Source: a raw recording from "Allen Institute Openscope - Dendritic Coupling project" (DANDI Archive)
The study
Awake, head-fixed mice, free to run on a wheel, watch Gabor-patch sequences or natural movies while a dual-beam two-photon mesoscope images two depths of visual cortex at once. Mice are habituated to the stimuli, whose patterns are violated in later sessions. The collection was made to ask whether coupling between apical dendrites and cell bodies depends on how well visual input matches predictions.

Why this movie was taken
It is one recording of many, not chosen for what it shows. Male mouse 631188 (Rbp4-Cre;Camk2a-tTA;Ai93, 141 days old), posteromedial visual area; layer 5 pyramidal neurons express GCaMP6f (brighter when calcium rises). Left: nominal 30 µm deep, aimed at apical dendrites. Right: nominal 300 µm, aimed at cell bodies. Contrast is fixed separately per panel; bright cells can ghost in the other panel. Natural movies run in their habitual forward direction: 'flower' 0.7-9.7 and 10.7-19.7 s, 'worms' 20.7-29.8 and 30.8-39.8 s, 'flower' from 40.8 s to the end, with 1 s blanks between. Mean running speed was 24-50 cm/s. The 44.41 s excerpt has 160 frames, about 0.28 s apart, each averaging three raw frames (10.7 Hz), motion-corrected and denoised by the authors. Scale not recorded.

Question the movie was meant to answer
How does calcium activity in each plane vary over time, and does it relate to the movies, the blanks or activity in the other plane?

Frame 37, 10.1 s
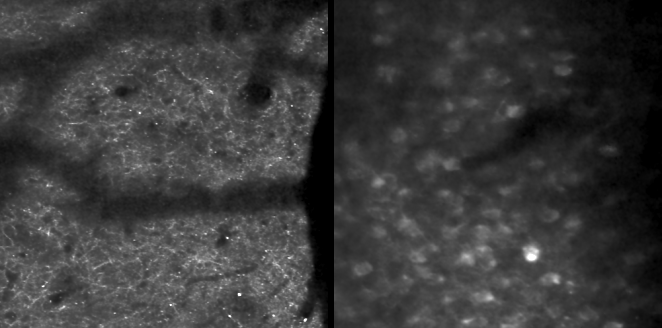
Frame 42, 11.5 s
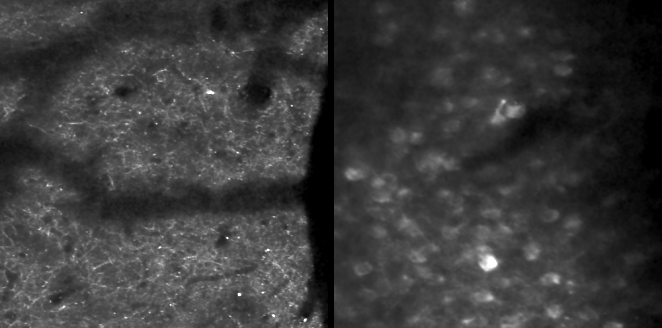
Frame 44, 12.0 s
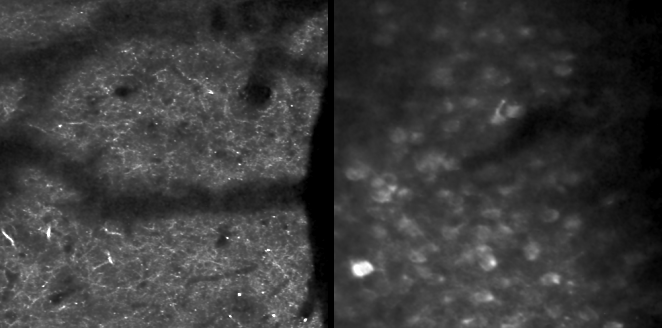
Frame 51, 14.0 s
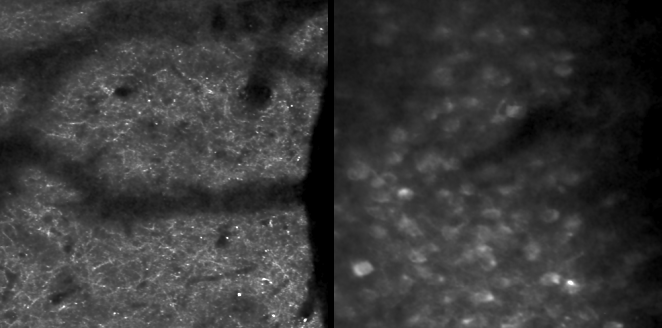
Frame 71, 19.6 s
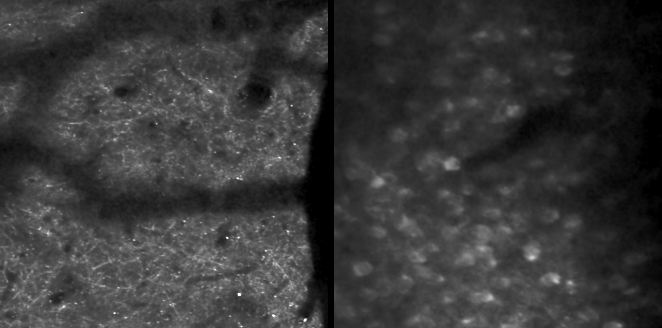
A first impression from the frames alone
A soma active almost only around clip endings, after either movie. Seen: the cluster soma is bright in the opening blank, then rises around 10.1, 19.6-19.8, weakly 29.9, and 39.9 s, and not clearly at other times. Both clips precede these rises, so shared image content is an unlikely drive. In some showings activity begins before offset (its neighbour at 9.2 s, both cells slightly at 19.6 s). Inference: this could be an off response, or anticipation of the end of a habituated 9 s clip. The weaker responses after the first worms clip suggest that the preceding content changes the gain.

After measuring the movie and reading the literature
Some visual neurons fire when a clip ends
In one mouse's visual cortex, a few deep-layer nerve cells (6 of 78 in this recording, only about half of them nearly silent otherwise) brighten around the moment a film clip gives way to a blank screen, which looks like an ordinary reaction to the change and does not show that the mouse anticipates it.

When a film gives way to a blank screen, visual neurons commonly react to the change. Do two layer 5 somata in area PM fire almost only then, and do they foresee it?

What speaks against the finding comes first. Cell B, the one that rises at 10.1 s, also fires strongly in mid-worms, at 23.5 and 33.2 s. The first reader's "only around endings" fits the other soma, A. And the decisive tests, clips cut short or of unpredictable length, are not in these recordings.

What is seen: A's sharp rises come only near three of the four endings, with a weak one at the fourth; its first begins half a second before the clip ends. Of 78 cells in the field, six brighten at three or more of the four endings, after two different clips. Near the end the count is five or six, at any other moment of the clip zero to three, and the excess mostly survives stricter thresholds. Three of the six are nearly silent otherwise; three, including B, are not. A cruder scan that allowed content-locked cells showed no excess special to endings.

In the same mouse's LM recording, six of 76 cells brighten after three of three flower endings but not after the one worms ending. This supports a strong end-of-clip response, but not one independent of the clip, and the population was quiet before that worms ending. In PM of two other mice, 0 of 67 and 1 weak cell of 85 qualify, so the finding belongs to one mouse.

Could the processing produce it? Averaging three raw frames, denoising and straddling bins can shift a rise by about one frame, enough for the early bins at 19.55 s but not for A's event at 9.22 s. They do not create soma-shaped transients at the endings. Motion is at most 0.2 px. Choosing a 44 s excerpt with four endings does leave room for chance; trace shifting matched the result in 2 of 153 shifts, without correction for choosing the cells.

I favour a response to the clip-to-blank change (about 60%). Cause is inferred: last images, state or eye movement remain possible. A fixed latency was tested in LM and not shown. Anticipation rests on one clear early event and one doubtful bin. The gain claim is confounded, and cell C contradicts it.

The record does not report this. The nearest paper opened, PMC10192216, describes offset-aligned transients for simpler stimuli; PMC12094227 describes offset-peaking clusters. Only the natural-clip, single-cell examples are new.

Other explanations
1. Response to the last images of the clip, or a mixture (about 20%). For: A at 9.22 s, early bins at 19.55 s, LM flower-only. Against: in PM two different clips both work; A's early event does not recur at the matching moment of the second flower (19.0-19.3 s, -0.02 to -0.06).
2. Anticipation of the end of a habituated 9 s clip (about 6%). For: the same early events. Against: no clear lead at 29.8 or 39.8 s; most LM cells do not lead; bin straddling or temporal smearing by the denoiser (type not stated in the record) would also give small early values, though neither explains 9.22 s.
3. Chance, run-related or eye-movement alignment (about 11%). For: four ends, selected cells, B active mid-clip, fast running in PM, eye position unavailable. Against: phase scan and shift test; in LM the mouse is still or slow (0-6 cm/s) at the three ends.
4. Motion, light leak, crosstalk, processing (about 3%). Against: <=0.2 px shifts, soma-shaped transients, dark pixels drift only slowly.
Gain claim: A and B average less after worms (worms 0.34-1.13, flower 0.39-2.41; the first worms end is weakest), but C goes the other way (0.20, 0.31 vs 0.58, 0.80). Two ends per movie; content, order and running are confounded.

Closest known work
Nearest: PMC10192216 (opened, passages). Same programme, somata and apical dendrites; transients at stimulus-to-grey offsets, used to check alignment. Differs: Gabor/visual flow stimuli, ROI averages. Left as new: only single-cell examples at natural-clip ends in layer 5 of PM and LM in one mouse.
PMC12094227 (opened, passages): mouse visual cortex spiking, clusters peaking at image offset or active between images, attributed to OFF/rebound and possibly temporal expectation. Differs: 250 ms images, task, Neuropixels.
PMC4537103 (opened, passages): late rebound after brief flashes in V1, distinguished by its authors from the well-known OFF response; not evident for flashes >200 ms, so not a direct explanation.
PMC8397750, PMC11933010, PMC13648356: opened, passages only; no clip-end result found in them.

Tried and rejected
Motion jump at offsets: <=0.2 px. Screen-light leak as a photometer: dark pixels drift slowly with tissue brightness, unusable. Fraction-of-rises phase scan came out against specificity: equal or higher peaks at other phases, e.g. PM 1.68 at offset vs 2.05 at +1.7 s; rec_15985757 0.86 at offset. It mixes in content-locked cells repeated by the same clip, so a >=3-of-4-ends test was used. Fixed-latency reading of LM first bins: not supported by the fractions, withdrawn. Same cells in the Gabor session: probably refound, 1.5 s modulation above the null median but within its maximum. A's own tuft: ghost plus scattered patches, inconclusive.

